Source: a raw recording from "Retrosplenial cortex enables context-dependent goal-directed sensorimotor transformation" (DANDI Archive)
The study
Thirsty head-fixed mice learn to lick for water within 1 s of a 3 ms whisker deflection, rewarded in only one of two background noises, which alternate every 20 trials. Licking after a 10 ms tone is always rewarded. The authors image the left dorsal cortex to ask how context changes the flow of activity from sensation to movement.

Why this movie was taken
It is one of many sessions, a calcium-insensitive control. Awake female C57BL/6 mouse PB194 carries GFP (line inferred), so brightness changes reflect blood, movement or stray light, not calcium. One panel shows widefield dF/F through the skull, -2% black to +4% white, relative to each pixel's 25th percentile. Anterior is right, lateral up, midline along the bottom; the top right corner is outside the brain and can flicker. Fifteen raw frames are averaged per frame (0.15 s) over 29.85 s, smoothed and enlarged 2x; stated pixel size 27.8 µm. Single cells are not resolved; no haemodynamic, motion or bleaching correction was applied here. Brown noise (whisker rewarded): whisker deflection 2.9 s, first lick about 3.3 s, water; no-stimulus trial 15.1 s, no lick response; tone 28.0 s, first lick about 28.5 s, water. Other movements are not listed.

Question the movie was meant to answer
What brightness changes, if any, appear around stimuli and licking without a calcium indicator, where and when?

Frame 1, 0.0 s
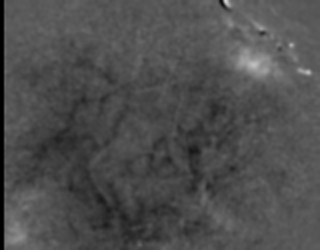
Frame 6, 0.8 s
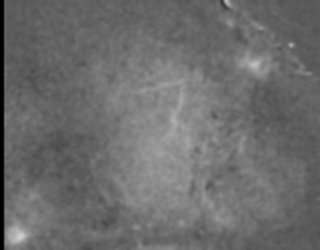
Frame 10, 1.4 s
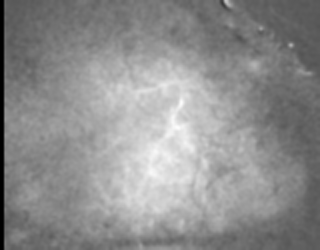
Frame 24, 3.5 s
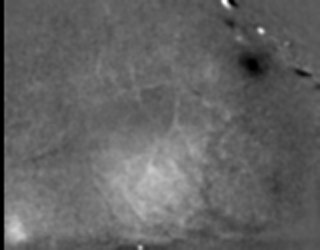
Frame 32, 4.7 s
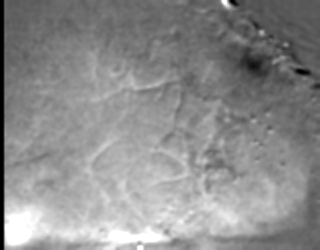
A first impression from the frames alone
The frontal-border vessel network holds one state for about 10 s, then reverses, largely independent of neighbouring swings. Seen: this network is dark or mottled at 0.0-0.8 s, shows thin bright crooked lines and a small bright focus or ring from about 8.4 to 19.5 s, and is dark from about 23.9 s to the end. While it stays bright, the medial tree beside it goes from bright to black and back (12.4-14.4 s) and dims again (18.8-19.1 s). At 29.9 s a narrow dark branch lies close to where the bright line was at 16.2-17.0 s. Inference: one small arterial or venous network may have a slow tone cycle of its own (constricted, then dilated), superimposed on the faster regional swings. A slow drift in brain position or focus could also give persistent thin lines. The notes mention the dark branch late but not this long bright phase.

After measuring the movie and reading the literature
Small frontal spot and vessel branches reverse slowly
In one 30-second clip from a mouse with a calcium-blind marker, a small patch near the frontal border, dominated by one compact spot, was relatively bright for about 15 seconds and then darkened once, while the vessel tree beside it swung several times; the patch did not behave as one unit and its cause is untested.

The strongest evidence against the original reading comes first. About half of the measured patch is one compact bright spot. Without it, the remaining vessel lines lose most of their persistence (4 s autocorrelation 0.47 to 0.14) and nearly fade at 12-13.5 s, when the neighbouring tree is black. The patch also shares part of the regional brightness (r 0.42). The title claim, a network holding one state, is therefore not confirmed as a unit.

What survives is narrower: in one clip, one reversal. The whole patch is mostly bright from 4 to 19 s, peaks at 17 s and is dark by 27 s, while the branching tree beside it swings several times (r -0.15, p 0.56). The straight branch also goes from bright to dark. Other parts follow different schedules, and a second spot runs the opposite way.

Movement is an obvious suspect, since fine relief is strong here whenever the brain shifts. Yet removing motion patterns learned elsewhere leaves the trace unchanged, and two moments with closely matching brain margins have opposite signs. A cross-profile shows the straight line changing sign in place. Raw-frame registration and focus shift could not be tested. The percentile baseline moves zero, so the fall matters more than the crossing, and a 30 s excerpt can make any slow drift look like a reversal.

The network did not repeat as a unit in any of three other movies. In the one other session from this animal, the straight branch again went slowly from bright to dark, but the focus and other branches did not. Slow patches by the same rule occupied 7 of 9 boxes in this band here, none of 9 in that session or in PB201, and 3 of 9 in PB193; some also occur outside the band. Slowness is thus neither constant nor unique.

The best account is separate small vessel segments changing blood content. That is inferred from the marker, the line shapes and known darkening of GFP by dilating vessels (PMC12119086), not measured as calibre. Dural or skull vessels remain possible because bone was intact and dural vessels can oppose pial ones (PMC4181491), but opposition to the tree was not robust, and in the second session the focus followed the tree (r +0.62).

Source passages describe controls only by absent sensory-evoked activity. What is left as new is a single local example of known vascular contamination.

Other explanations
1. Compact foci as something other than a vessel (marrow, cells, debris, depth change), giving most of the persistence: about 15%. For: focus removal, autocorrelation 0.47 to 0.14; two foci drift oppositely. Against: the straight branch also reverses.
2. Movement or focus drift: about 10%. For: the patch lies where fine relief is strong; z shift untested. Against: checks.
3. One small network with its own slow tone cycle (first reader): about 7%. For: long positive phase and reversal. Against: parts incoherent, focus-dependent, one reversal only, not repeated as a unit.
4. Dural or skull vessels opposing pial vessels, an anatomical version of the main account: about 10%. For: intact-skull imaging; straight branch versus tree r -0.34, p 0.08 here and -0.45, p 0.015 in the second session. Against: after motion removal -0.32, p 0.10 and -0.33, p 0.13; in the second session the focus correlates positively with the tree, +0.62, p 0.01, and the whole mask +0.39, p 0.048. Suture position is my inference; no bone landmark seen.
5. Delayed response to the tree: best low-pass r -0.77 at 8 s, chosen among eight constants with few swings; not decidable.

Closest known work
Nearest: PMC12119086 (opened, passages): GFP signals in mouse cortex follow vessel dilation and are spatially heterogeneous. Same: blood darkening calcium-insensitive GFP. What is left as new: only one example of a slow local reversal in small structures at the frontal border through intact skull.
PMC11023696 (opened, passages): irregular spontaneous vasomotion in awake mice, partly through intact skull. Differs: stresses synchrony across regions.
PMC4181491 (opened, whole abstract): most dural vessels constrict in running while all pial vessels dilate. Differs: two-photon diameter, locomotion.
PMC11931294 (opened, passages): draining and meningeal veins lose haemoglobin early in locomotion while barrel cortex gains. Differs: region and trigger.

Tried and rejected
Motion as main cause. ICA splits the patch over several components. First same-rule null gave NaN autocorrelations; its run-length null outside the band had 95% 12.4 s, 99% 14.8 s, maximum 17.2 s; a four-movie version returned nothing. The repaired null uses the best of up to 16 overlapping-rule masks per box and overlapping boxes, so it gives counts, not p values. Low-pass fits undecidable. Opposition to the tree not significant here and not robust to motion removal in the second session. Regional correlation 0.42 goes against independence.
Processing: the 25th-percentile baseline shifts zero but cannot create a later fall; averaging 15 frames and 0.8 px smoothing blur pulsation and edges, and aliasing into this trend is unlikely but not tested on raw frames. High-pass filtering removes the regional swing but could leave residues. The 30 s excerpt makes any slow drift look like a single reversal, so no cycle can be claimed.

